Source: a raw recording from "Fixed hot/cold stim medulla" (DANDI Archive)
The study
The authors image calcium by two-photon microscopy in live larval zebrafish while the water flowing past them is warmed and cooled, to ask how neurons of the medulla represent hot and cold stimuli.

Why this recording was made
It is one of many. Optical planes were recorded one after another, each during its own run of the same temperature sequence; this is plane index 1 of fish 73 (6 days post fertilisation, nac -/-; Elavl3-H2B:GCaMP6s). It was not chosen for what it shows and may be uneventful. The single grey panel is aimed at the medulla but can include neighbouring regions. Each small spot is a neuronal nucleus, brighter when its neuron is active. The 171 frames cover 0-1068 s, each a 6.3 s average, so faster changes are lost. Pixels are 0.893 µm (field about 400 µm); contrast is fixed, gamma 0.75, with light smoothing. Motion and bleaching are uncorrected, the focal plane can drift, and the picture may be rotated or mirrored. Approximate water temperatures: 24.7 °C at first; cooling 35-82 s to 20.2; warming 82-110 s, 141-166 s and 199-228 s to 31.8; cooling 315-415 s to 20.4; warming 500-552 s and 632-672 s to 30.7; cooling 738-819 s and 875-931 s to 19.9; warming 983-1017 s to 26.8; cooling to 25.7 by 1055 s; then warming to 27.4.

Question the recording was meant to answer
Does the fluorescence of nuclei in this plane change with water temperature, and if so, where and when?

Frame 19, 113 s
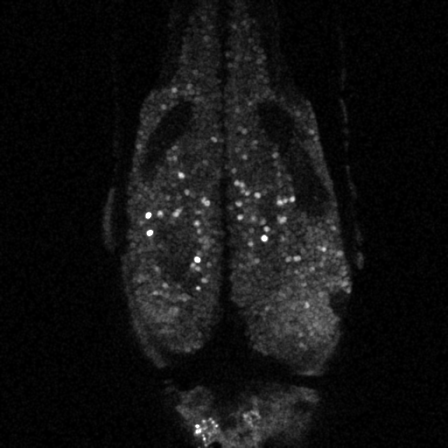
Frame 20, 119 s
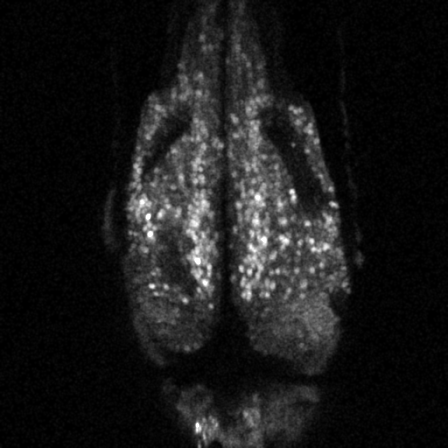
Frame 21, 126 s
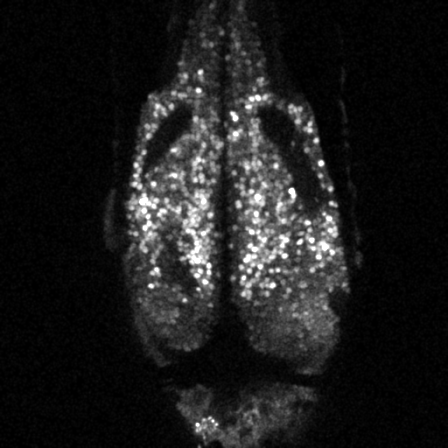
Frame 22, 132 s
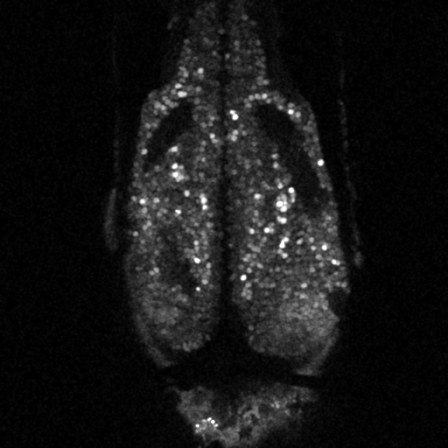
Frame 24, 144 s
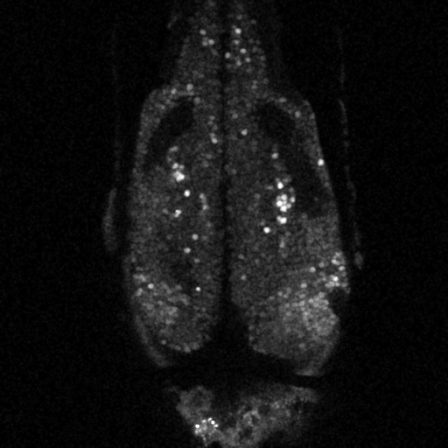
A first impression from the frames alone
The same lateral pair appears to fire before both large rewarming bursts. Seen: two lateral nuclei switch on by 101-113 s and stay bright through the burst at 119-126 s. Two nuclei with the same spacing, at the same site once tissue sliding is allowed for, switch on by 528 s, one average before the 534 s burst. Their matched identity is my inference. They are not obvious in the later warming steps toward about 30 °C, nor before the smaller 1005 s burst, when different nuclei beside the other lobe lit first. Known: trigeminal afferents carry thermal signals into the lateral hindbrain. Inference: these neurons may relay release from cold, or rising temperature from a cold start, to premotor circuits. That would be a more specific response than the summary's 'not convincingly for heat'.

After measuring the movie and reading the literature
Two hindbrain neurons light before two rewarming bursts
In one larval zebrafish, the same two neighbouring hindbrain neurons switched on just before a large wave of nerve-cell activity at two of three rewarmings from cold, but stayed almost silent at the third; what drives them is untested.

The third cold-start rewarming counts against the proposed meaning, and the deciding tests (tail recording, valve times, unaveraged frames, ablation) are not available. What stands is the sighting: 2 of 2 large bursts, 2 of 3 rewarmings, one fish.

Two nuclei about 16 µm apart, at the lateral edge of one half of the hindbrain, are dark until 94 s, jump to near the display ceiling at 100 s, and stay bright through a burst of 244 then 324 detected nuclei at 119-126 s. At 528 s two nuclei jump one average before a 151-nucleus burst. After registration the sightings coincide within a pixel, so the reader's inferred identity is right. They rank first and second of 748 nuclei by pre-burst rise in both episodes, though by a test on the same two events. Focus near the pair was similar before both episodes and before the third rewarming.

The pair is not alone. It leads a small early group, including a lateral nucleus on the other side, and switches on in a frame where 37 nuclei rise. The order in which 85 shared nuclei join is alike in the two bursts (rho 0.60), more so than swapping values among neighbours gives (maximum 0.43). It is not shared with the surges at 627 or 1005 s (-0.08 to 0.24). The two bursts therefore look like one kind of event with its own recruitment order.

Release from cold is only partly supported. Both onsets fall on rising temperature near 22 °C, and the pair was not raised before 23 other sharp surges. But the third and fastest warming, from 19.1 °C, left it silent while 56 nuclei were active at 1005 s, and 0 of 21 rewarming-associated nuclei scored in that window. A reliable thermal relay would not do this; an adapting or state-gated cell, or one tied to a particular movement, could.

Other movies add little. None holds these cells. A medial pair in fish 92 lit before a first-rewarming burst and at the third rewarming without one, but also at other times, and missed the second.

Averaging cannot make the 19 s lead of episode 1, but episode 2's lead is one average and its order within that is unknown; saturation hides amplitude. Projection is not involved: it is a single plane.

The record reports no results and no paper was found (a check and searches). Hindbrain cells leading saccades by seconds are known. Left as new is a two-event case during rewarming; sensory origin, motor role and cause are untested.

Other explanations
Premotor, struggle or arousal cells for one event type, with warming only raising its likelihood: 28%. For: coupling to the two largest bursts, order specific to them, frame 20 looks motion-blurred. Against: on for about 19 s before burst 1, silent before 23 other sharp surges. Not separable without tail records. 
Chance from two events chosen after the fact: 12%. The p of 0.0003 for shared leaders treats nuclei as independent and is optimistic; the neighbour-swapped control is the fairer test, and the order still exceeds it. It shows a shared order between two bursts, not a link to temperature. 
Focus or drift: under 3%. Quiet averages match locally between frames 10-16 and 78-84 (r=0.90 in the pair box), and with frames 153-159 (0.86, 0.80), residual shift at most 0.1 px. Focus was different in frames 26-32 and 102-108 (r about 0.6-0.8), so silence during the warm steps is less secure than silence at the third rewarming. 
Averaging: a burst beginning late in frame 85 could mimic the episode 2 lead; the pair is already at 0.94-0.96 of its burst level there (population median 0.25), but saturation limits this. Episode 1 spans three averages, so averaging cannot produce it. 
Habituation or state change: fits the third silence, untestable. Flow switching rather than temperature: not excluded.

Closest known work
Nearest opened: PMC8260785 (passages). Larval zebrafish hindbrain neurons with a nuclear calcium sensor rise several seconds before spontaneous saccades; ablation delays saccades. Same: hindbrain cells leading an event by seconds. Differs: eye movements in the dark, ramping, many trials, no temperature. What is left as new is only a two-event case, during rewarming, of step-like early cells at a lateral site. 
PMC7607007 (passages): sensory neurons of the pectoral fin lie lateral and dorsal in rhombomeres 7/8. A possible identity; anatomy only, no thermal response, match not established. 
PMC10624821 (abstract only): Drosophila thermosensory ON transients prime escape. Similar in concept; insect, either direction of change. 
PMC6134141 (abstract only): zebrafish hindbrain activity with tail tracking; visual drive. 
A heat-evoked swimming paper recalled from memory could not be reached; no claim rests on it.

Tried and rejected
Identity mismatch. Drift or focus. A general premotor lead: not raised before 23 of 26 sharp surges; the three others are its own onset and the two bursts. Faithful rewarming relay: fails at 1 of 3. Uniqueness: other leaders exist. Position effect: lead correlates with vertical position (rho 0.41 and 0.24), but neighbour-swapping does not explain the shared order. 
Other movies: the rewarming-exclusive test (windows 1 and 2) gave 22 cells in the main movie including the pair (positive control), 0 in three other planes of fish 73, 1 in fish 92, 0 in fish 71. The looser 2-of-3 test gave 2-10 cells per movie, p 0.026-0.135 from strongly correlated time shifts: weak. 
Fish 92 analogue, narrowed: cells (264,249) and (268,264) light at frames 15-18, before a burst in which 122 nuclei rise at frame 18, and at 160-161 with no comparable surge (15-35 nuclei rising per frame). They also light at 100-101, and one at 37-39, 48-49 and 117; they miss the second rewarming and the 130-nucleus surge at frame 91. So they are neither exclusive to rewarming nor a general burst lead.

